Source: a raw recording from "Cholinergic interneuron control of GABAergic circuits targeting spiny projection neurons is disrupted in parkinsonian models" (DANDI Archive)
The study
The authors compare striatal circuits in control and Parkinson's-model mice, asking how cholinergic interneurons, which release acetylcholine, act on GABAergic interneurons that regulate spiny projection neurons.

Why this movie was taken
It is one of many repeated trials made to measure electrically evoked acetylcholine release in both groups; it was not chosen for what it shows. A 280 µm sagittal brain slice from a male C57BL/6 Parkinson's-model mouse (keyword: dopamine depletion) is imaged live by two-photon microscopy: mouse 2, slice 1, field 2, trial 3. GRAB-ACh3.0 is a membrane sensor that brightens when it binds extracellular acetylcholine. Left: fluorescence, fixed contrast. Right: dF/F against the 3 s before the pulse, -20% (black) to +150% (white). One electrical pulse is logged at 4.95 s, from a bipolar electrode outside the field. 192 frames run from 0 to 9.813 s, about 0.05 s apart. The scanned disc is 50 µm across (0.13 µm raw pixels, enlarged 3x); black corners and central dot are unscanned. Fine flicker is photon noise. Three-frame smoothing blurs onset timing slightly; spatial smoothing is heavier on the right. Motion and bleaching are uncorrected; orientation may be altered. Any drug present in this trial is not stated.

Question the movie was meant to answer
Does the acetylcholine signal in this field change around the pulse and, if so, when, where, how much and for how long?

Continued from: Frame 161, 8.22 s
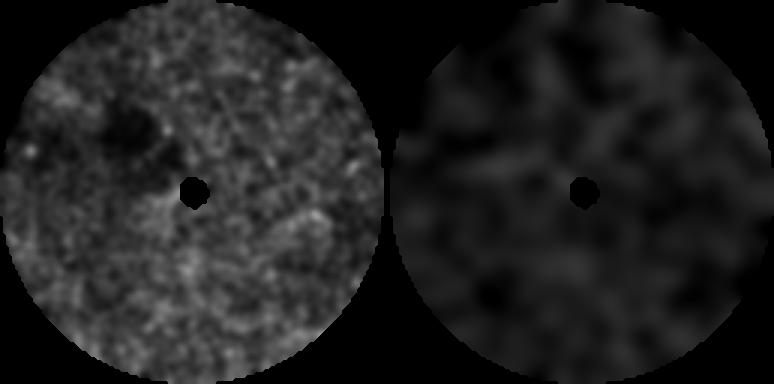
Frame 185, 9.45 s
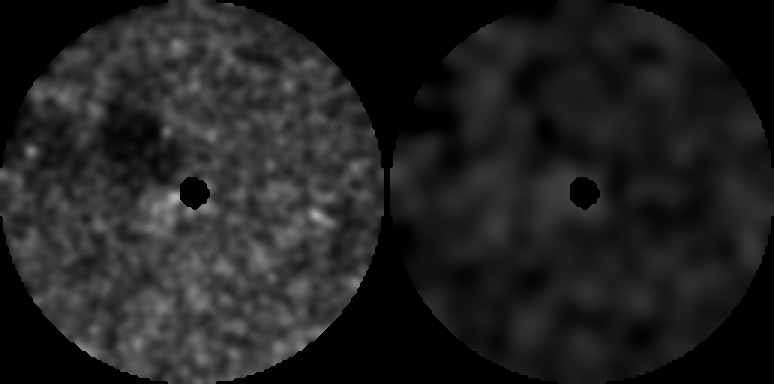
The neuropil shows no late acetylcholine release at 9.45 s, 4.5 s after the pulse. Most dF/F stays within roughly 10% of baseline, averaging 3-4% below it, as slow sensor bleaching would leave it. A patch near 15-20% beside the unscanned centre at 9.45 s, and a slightly stronger one at the rim near the dim zone at 9.25 s, lack the persistence needed to separate local release from noise. The gap and bright landmark stay put, although the landmark's arc now shows only as a short streak, so its cell-like outline remains doubtful.

For this field, one pulse produced one broad transient: roughly 90-100% dF/F on average in neuropil within about 0.1 s, half gone by about 0.25 s, and near baseline by 0.55-0.8 s. Synchronous release followed by acetylcholinesterase clearance, slowed in the readout by GRAB-ACh3.0 unbinding, would explain it. Cholinergic axons in this Parkinson's-model slice therefore remain releasable, but whether they release more or less than control axons needs matched trials.

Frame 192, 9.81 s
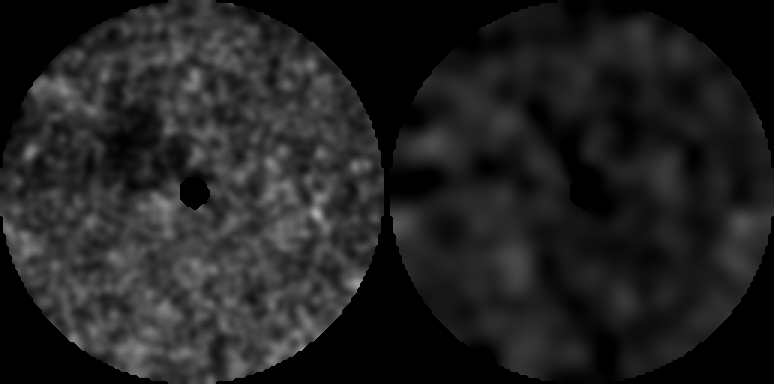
The neuropil ends the recording at rest, with no late acetylcholine release in the 4.9 s after the pulse. The patch beside the unscanned centre lasts to about 9.56 s and is gone by 9.66 s, too brief and weak to separate local release from noise.

At 9.81 s bright patches reach roughly 20-30% and dark ones, including a streak along the gap's inner lobe, approach -20%. Because they go in opposite directions, neither a shared burst nor a shared pause of cholinergic axons explains them; the last frame probably has fewer neighbours to average with, so it is noisier. The gap and bright landmark remain in place.

The movie thus shows one field-wide transient and a return to rest, with a residual deficit of 3-4% that fits slow bleaching already under way before the pulse. Acetylcholinesterase clearance is the likely reason the transient is brief, but no blocker test here confirms that, nor can this trial show what dopamine depletion changes or how GABAergic interneurons respond.

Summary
In striatum, cholinergic interneurons spread acetylcholine through dense axonal arbors, and acetylcholinesterase normally removes it quickly. GRAB-ACh3.0 on membranes of this neuropil reported no distinct release from 0 to 4.83 s, although steady tone or small unsynchronized events could be hidden. Around the 4.95 s pulse, acetylcholine rose across the neuropil, probably because many axons released together. The signal was steep at 4.93 s, reached roughly 90-100% dF/F on average in neuropil at 4.98-5.03 s and was falling by 5.09 s. It fell along a single exponential of about 0.19 s, had halved by about 5.19 s and was near baseline by 5.50-5.75 s. Enzymatic clearance, diffusion and sensor unbinding probably shaped this decay together. A two-lobed, sensor-poor structure, probably one or two cell bodies, responded little, as did a bright landmark that is probably partly autofluorescent. The rim rose about one frame (0.05 s) after the centre; the same lag appears in five other recordings, two of them from a control mouse, so it reflects scan timing, not spreading transmitter. No second release followed through 9.81 s, the structure stayed in place, and the field dimmed slowly by roughly 9% overall, most simply through bleaching.

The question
Yes: this movie clearly shows a change in the acetylcholine signal around the pulse. The field is at baseline at 4.83 s and rising at 4.88 s, a lead that smoothing can explain. The rise covers nearly all neuropil, sparing mainly the sensor-poor gap. Its average over the whole field peaks near 89% at 5.03 s, halves by about 5.19 s (0.24 s after the pulse), falls below a tenth of its peak by 5.50 s and is within noise of baseline by 5.75 s, so it lasts about 0.6-0.8 s. A repeat trial of the same field gave nearly the same peak (91%) and half-fall time (5.20 s). Exact onset, local release sites and true acetylcholine kinetics are only partly answered, and this trial alone cannot support a comparison with control mice.

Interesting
1. Acetylcholine rose broadly but unevenly, and the unevenness is reproducible: after setting aside the gap, the landmark and the centre-to-rim lag, the peak pattern still matched that of the repeat trial (correlation 0.69). One spot about 3 µm from the landmark reached roughly 120% both times. Local release density could cause this, but so could a fixed mix of responsive sensor and background light. I am confident of the pattern, not of its cause. Imaging the same field with a saturating acetylcholine dose, and with labelled cholinergic axons, could separate them.

2. The neuropil returned to rest without a visible undershoot or rebound; allowing for the slow dimming, the field stayed within about 1% of expectation. Cholinergic firing may not have paused in synchrony after the pulse, or resting tone may be too low to reveal a pause. Confidence in the cause is low. Recording cholinergic interneurons during imaging, and measuring resting tone with scopolamine, which blocks this sensor's transients [PMC10579353], would separate these.

3. A rim stretch opposite the gap stayed brighter during decay, about 35% at 5.39 s against 16% for the rim as a whole, and did so again in the repeat trial (36% against 18%). Noise and scan timing alone are therefore less likely; slower local clearance or stronger release is possible, but this dim tissue beside bright structures could also mislead. Confidence is low to moderate. Repeating trials with the field shifted, then with partial acetylcholinesterase inhibition, would show whether the delay belongs to the tissue.

